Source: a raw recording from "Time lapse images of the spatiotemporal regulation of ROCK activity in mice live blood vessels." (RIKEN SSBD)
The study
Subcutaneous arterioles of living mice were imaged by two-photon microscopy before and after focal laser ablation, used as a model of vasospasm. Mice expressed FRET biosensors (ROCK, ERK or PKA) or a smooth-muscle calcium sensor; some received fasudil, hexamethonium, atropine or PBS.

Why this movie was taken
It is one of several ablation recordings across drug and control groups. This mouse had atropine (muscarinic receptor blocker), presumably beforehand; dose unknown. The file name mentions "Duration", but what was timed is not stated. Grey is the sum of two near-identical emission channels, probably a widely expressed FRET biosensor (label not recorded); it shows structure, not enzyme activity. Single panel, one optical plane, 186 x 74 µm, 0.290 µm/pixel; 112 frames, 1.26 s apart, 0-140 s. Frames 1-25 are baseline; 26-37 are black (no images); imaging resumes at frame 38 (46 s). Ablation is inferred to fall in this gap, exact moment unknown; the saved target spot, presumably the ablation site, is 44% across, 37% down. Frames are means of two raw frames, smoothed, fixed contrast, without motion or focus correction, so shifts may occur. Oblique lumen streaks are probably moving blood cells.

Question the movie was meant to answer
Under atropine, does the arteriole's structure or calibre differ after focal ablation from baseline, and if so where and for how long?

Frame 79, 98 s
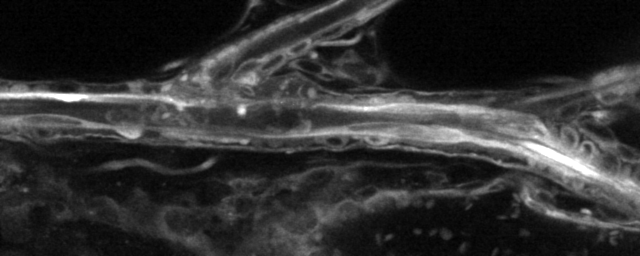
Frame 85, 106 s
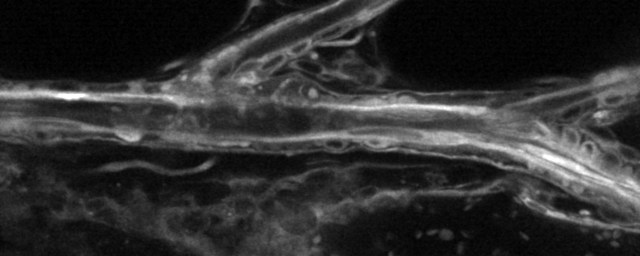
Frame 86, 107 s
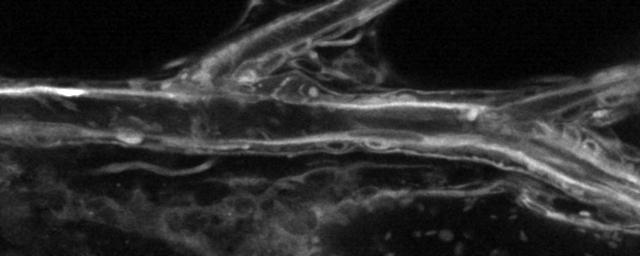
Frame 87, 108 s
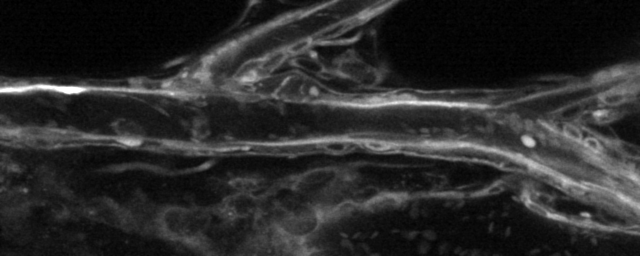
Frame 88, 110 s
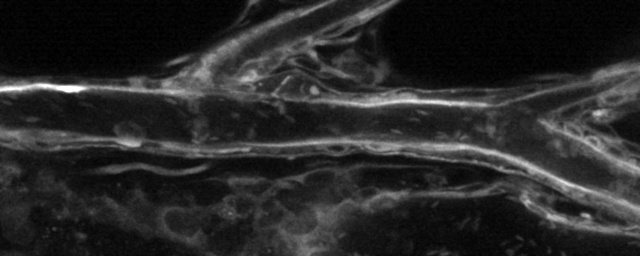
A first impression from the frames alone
After a long slow easing, the constricted arteriole springs open within about 4 s and overshoots its resting calibre. Frames: a lumen of only a few micrometres persists to 106 s. Between 106 and 110 s the inner and outer borders then move out together along the parent vessel, and the compact core of the lower fork limb splits into an open channel between 106 and 107 s. By 117 s calibre is slightly above baseline. Established: a vessel with active wall tension can be mechanically unstable near closure, so it can open abruptly once force falls below pressure (critical opening). Inference: smooth muscle probably relaxed gradually, and the jump reflects a mechanical threshold rather than a sudden signal. The overshoot suggests lost tone or reactive dilation.

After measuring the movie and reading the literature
Clamped-shut arteriole pops open as blood returns
In one mouse artery narrowed by a laser injury, the walls loosened slowly for about half a minute, then the whole visible length widened within about five seconds as stalled blood began to move again, ending wider than before at most places measured.

What cannot be tested comes first: no pressure, calcium or ROCK signal accompanies this movie, so the cause of the jump is inferred.

After laser injury most of this arteriole clamped down, and blood in the part that stayed open beside the lesion became almost stationary. The walls eased at 0.1-0.3 % of resting width per second, then at 4-7.5 % per second at all five positions tracked. About two thirds or more of the widening came in and after that jump, over four to five frames. Inner width ended 12-43 % above baseline at eight of nine positions, and not near the fork. The first reader's observation stands, except that the stretch beside the lesion was not nearly closed and a side branch had reopened about 29 s earlier.

The texture of blood in the open stretch repeated from frame to frame during spasm (correlation up to 0.95), as still tissue does, and stopped repeating at frames 85-88 (0.16; baseline flow 0.03). Motion in a neighbouring large vessel returned at frame 87. Positions at 0.77-0.98 of resting width widened nearly together, and so did the already open stretch. A separate threshold for each segment predicts neither. I favour an inlet giving way and returning pressure inflating a softened vessel (0.65). Sudden conducted relaxation remains possible (0.15): widening begins slightly before the jump, flow and widening cannot be ordered at 1.26 s, and timing along the vessel is no clean wave. A cruder flicker measure did not drop during spasm.

Averaging two raw frames can blur a step but not create one. Distant tissue stays registered across the jump (0 px, r=0.90), although tissue nearer the vessel changes more than in control pairs (0.72 against 0.92-0.96). A single plane can misstate calibre.

Of five other movies, two atropine recordings show a clear one-frame step on the left of the lesion, a third shows smaller steps, hexamethonium is mostly gradual with local jumps in two of ten strips, and the control is unusable. The stasis test is uninformative in 7e and 4c, and overshoot is not general. No drug effect is claimed.

Critical closing and opening of toned arterioles is long established; PMC12941644, opened, restates it. What remains new is a measured single-vessel example after focal injury. I found none in ten searches, and did not find the source paper.

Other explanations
(a) Each segment crosses its own closure threshold (first reader): 0.15. For: slow then fast. Against: no common outer diameter among 5 positions, near-synchrony, an already open stretch widens too. May hold at an unseen inlet. (b) Sudden conducted relaxation or calcium step: 0.15. For: near-synchronous over 186 µm, overshoot, and small widening before the jump. Against: in 7e and 4c one side of the lesion opens without the other, but dead tissue could block conduction. Not excluded. (c) A plug dislodging: 0.03. For: bright cell moves at f86-87. Against: no filling mass seen in this plane. (d) Focus or out-of-plane lumen as the whole effect: 0.02. Against: walls part in opposite directions, tissue stays registered f85 to f89, stalled blood moves. A minor contribution to calibre is possible.

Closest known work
Nearest, opened in passages: PMC12941644, a review: tone can 'snap the vessel shut' below a critical closing pressure, flow staying minimal until pressure exceeds the threshold, citing Burton's instability analysis. Same: threshold-like transition. Differs: concept and whole-bed data. Left as new: only a filmed, measured single-arteriole reopening after focal injury with simultaneous stasis-to-flow. PMC7077429 (opened, passages): two-photon spasm after brain trauma; arteriole diameter about 93-96 % of baseline over hours; no abrupt opening in the passages read. PMC9481242 (opened, word search only): optogenetic arteriole constriction; one reference-list hit. PMC4188025 and PMC10942987: abstracts only, not opened. Burton-era papers: established background, not opened.

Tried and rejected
Threshold lumen runs return 0 where folded bright endothelium fills the lumen, so ridge tracking and half-height widths were used. Ridge tracks at x=100 and 140 jumped between wall layers and were left out of outer widths. A left-to-right wave is not claimed. A first draft put the post-f84 share of widening at 29-84 %; recomputed as 66-85 %. General overshoot is rejected: 7e and right-hand 2a positions end at or below baseline (e.g. 2a x=576, 11.6 to 8.1 µm), 7e x=420 11.9 to 7.0; 4c exceeds it at x=40-120 but not at x=190. In 4c the vessel right of the lesion narrows as the left opens and reopens later: unexplained. 2a has a focus shift of 3-4 px around f44-47, outside its steps.

